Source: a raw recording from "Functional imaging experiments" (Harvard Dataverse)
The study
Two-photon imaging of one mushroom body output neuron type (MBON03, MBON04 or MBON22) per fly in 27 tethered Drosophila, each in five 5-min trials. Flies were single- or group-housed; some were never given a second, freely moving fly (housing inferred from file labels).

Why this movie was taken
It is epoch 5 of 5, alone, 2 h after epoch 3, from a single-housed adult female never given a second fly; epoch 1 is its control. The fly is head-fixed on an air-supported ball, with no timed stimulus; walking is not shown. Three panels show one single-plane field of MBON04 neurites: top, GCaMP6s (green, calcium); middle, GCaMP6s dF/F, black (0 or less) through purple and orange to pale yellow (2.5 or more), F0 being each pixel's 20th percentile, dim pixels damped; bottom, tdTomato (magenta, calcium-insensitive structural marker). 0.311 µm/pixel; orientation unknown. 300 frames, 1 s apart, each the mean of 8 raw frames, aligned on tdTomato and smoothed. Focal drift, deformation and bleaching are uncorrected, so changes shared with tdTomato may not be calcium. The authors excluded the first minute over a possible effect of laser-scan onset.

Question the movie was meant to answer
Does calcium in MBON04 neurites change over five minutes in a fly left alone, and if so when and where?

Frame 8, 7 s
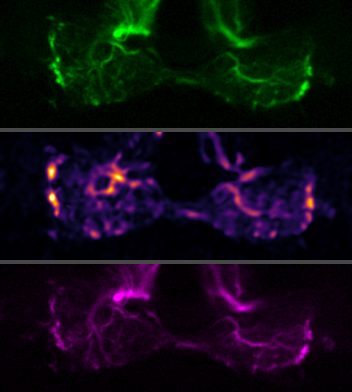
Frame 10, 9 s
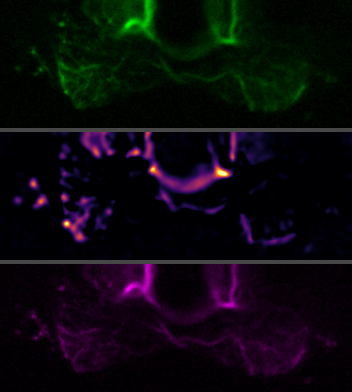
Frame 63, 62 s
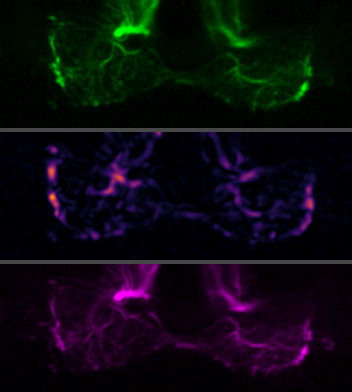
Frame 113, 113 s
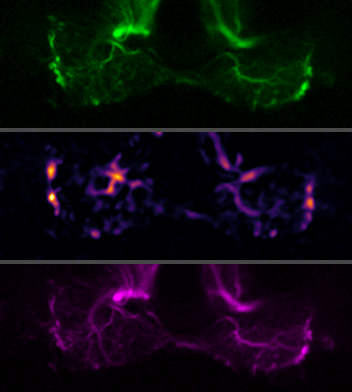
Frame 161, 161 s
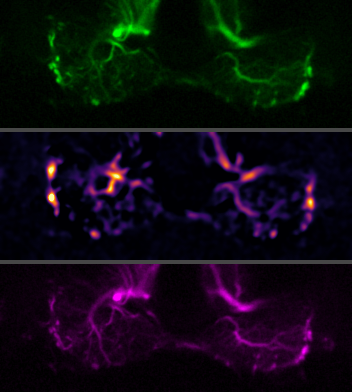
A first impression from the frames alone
The rocking is a near-square, two-position switch with an 8-12 s cycle. In the kymograph the branch signal switches on and off within about a frame. It holds for roughly 6-7 s in the arbor plane and about 3 s in the arc plane, then returns to nearly the same anatomy. A two-state waveform with dwell in both positions looks more like a pump alternating between two modes, or a held muscle contraction, than a brief twitch. Periodic heartbeat reversal, known in adult flies, could alternate haemolymph pressure in the head. Repeated proboscis extension, described during deep fly sleep, is another candidate. Neither is shown. If it is the heart, two-photon brain motion could serve as a readout of cardiac state.

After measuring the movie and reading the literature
Fly brain jolts rhythmically every ten seconds
In two of five recordings of one tethered fly, the latest two, the whole brain jolts a few micrometres for about three seconds roughly every ten seconds, in graded pulses whose cause was not observed.

Not tested, and decisive: nothing recorded with these frames shows heart, proboscis, walking or apparatus, and there is only one fly. The cause is therefore open.

What is seen is solid. In the last recording of this fly, about every ten seconds the imaged plane leaves the MBON04 arbor, passes to a neighbouring level where an arc-shaped tract appears, and comes back. The structural marker shows it too, so this is movement and not calcium. Rows exposed by alignment were filled by reflection, and the depth of that mirror gives the shift that was removed: 2.5-4.4 um at 12 of 12 pulses in the first run. The brain moves sideways as well as in depth.

The first reader's timing is right: a spectral peak of 9.6 s, and 17 of 17 intervals in the two runs at 8-12 s. The waveform claim is half right. A sinusoid is disfavoured, but with one-second averages a square switch cannot be separated from a smooth three-second pulse, or from a burst of twitches. The 'two positions' do not hold: pulses are graded, rise faster than they fall, often peak and decay, and start from a resting level that ramps and drifts. Contraction and relaxation fits better than a pump alternating between two modes; this is inference.

The rhythm occurs in 2 of 5 recordings, the last two; the first three show only irregular motion. It also lapses. In both rhythmic movies lapses tend to coincide with higher green relative to red at matched anatomy (r -0.78 and -0.61), hinting at a rhythm of quiet periods. That hint is weak. The same test was significant in the opposite direction in epoch 1, which has no rhythm; another form was not significant in epoch 5 (p 0.084); and late in epoch 5 the ratio falls without the rhythm returning. It cannot exclude an apparatus cycle.

Rhythmic proboscis extension occurs in sleeping tethered flies, and gluing the proboscis against brain motion is usual, but extensions repeat every 1.5 s (PMC10881036). Heartbeat reversal has a plausible timescale in mosquitoes, 3.96 s forward and 2.30 s backward; I found no adult-fly numbers. A deteriorating preparation may contribute.

The source paper was not found; the record mentions no rhythm. Movement-driven brain motion is a known nuisance. What remains new is a measured, late-appearing ten-second displacement in one fly. The next test is already deposited: raw 8-Hz frames against treadmill and video across 27 flies.

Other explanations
All are untested; percentages are judgement.
1. Proboscis extension or pharyngeal/head-muscle contraction (about 35%). For: faster rise than fall, graded amplitude. PMC10881036 reports rhythmic extensions in sleep and says the proboscis is usually glued in calcium imaging to prevent brain motion. Against: extensions within a burst come every 1.5 s, 95% within 1.8 s, so 10 s needs bursts or another muscle. Gluing in this fly unknown.
2. Heartbeat reversal or coupled abdominal pumping (about 25%). For: mosquitoes alternate 3.96 s forward and 2.30 s backward, with abdominal bursts of 2.83 s. Against: mosquito, shorter cycle; no adult-fly periods found; graded amplitude and lapses fit two fixed pump modes less well; absent in epochs 1-3.
3. Gut or crop movement, or slow leg pushes on the ball (about 10%).
4. Air supply, perfusion, stage or focus-drive cycle (about 20%). For: nearly the same period in two sessions about 1 h apart. Against: absent in three earlier sessions, 7-12 s intervals, graded amplitude, lapses. The calcium link is too weak to exclude it. No apparatus log.
5. Another cause (about 10%), including pure alignment or averaging artefact (under 5%): different anatomy enters the plane, which alignment cannot create.
6. Deteriorating preparation: about 30% as a contributing, non-exclusive cause.

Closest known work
Nearest: PMC10881036 (opened, passages): rhythmic proboscis extensions in sleeping tethered flies, and a remark that the proboscis is glued in calcium imaging to prevent brain motion. Same: a rhythmic movement of a tethered fly that can move the brain. Differs: 1.5-s interval, electrodes, no measured brain displacement. Left as new: a measured, late-appearing brain displacement of about 10-s period, in one fly.
PMC2944847 (opened, passages): mosquito heartbeat reversal with abdominal contraction periods; says reversal also occurs in Diptera: Brachycera and that glutamate and CCAP regulate heart direction in Drosophila. Differs: mosquito abdomen, shorter cycle, no brain.
PMC13542457 (opened, passages): 9 reversals per minute in mosquitoes; no brain motion.
PMC12188248 (opened, passages): extensions mark deep sleep; no brain motion in the passages read.
PMC6197219 (opened, passages): large tissue deformations during behaviour corrected by registration; nerve cord, no slow rhythm in the passages read.
PMC10076225 (opened, passages): behaviour-induced motion in neck imaging and neurons encoding proboscis extension; no slow brain rhythm in the passages read.
PMC8623483 and PMC2740824: opened at search words, no reversal data found.

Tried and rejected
Plain sinusoid: 4.0 simulated intermediate frames per cycle against about 2 seen here. Duplicated frames: none. Fixed two-position switch: graded shifts and peaks. Rhythm from the start of the session: no 8-12 s peak in epochs 1-3. Side-to-side lag: none at 1-s resolution. The isomap coordinate in epoch 2 has a degenerate flat stretch, so PC1 was used for the final comparison. The mirror-edge method reads one direction only, zeros mean 'not detected', and in epochs 1-3 it does not follow the plane coordinate (r 0.27, 0.08, -0.08). Calcium link as a general rule: fails; epochs 1-3 gave +0.48, -0.15, -0.28, and the epoch-5 regression test was not significant (p 0.084). Behaviour movie refused.
Could processing have made it? Rigid alignment and smoothing cannot bring new anatomy into the plane. Averaging 8 raw frames per second can turn a burst of fast twitches into one 3-s pulse, hide a heartbeat and round or sharpen edges, so transition time and plateau content are untested. The dF/F panel, with its percentile baseline and floor, exaggerates the square look; measurements therefore used tdTomato.

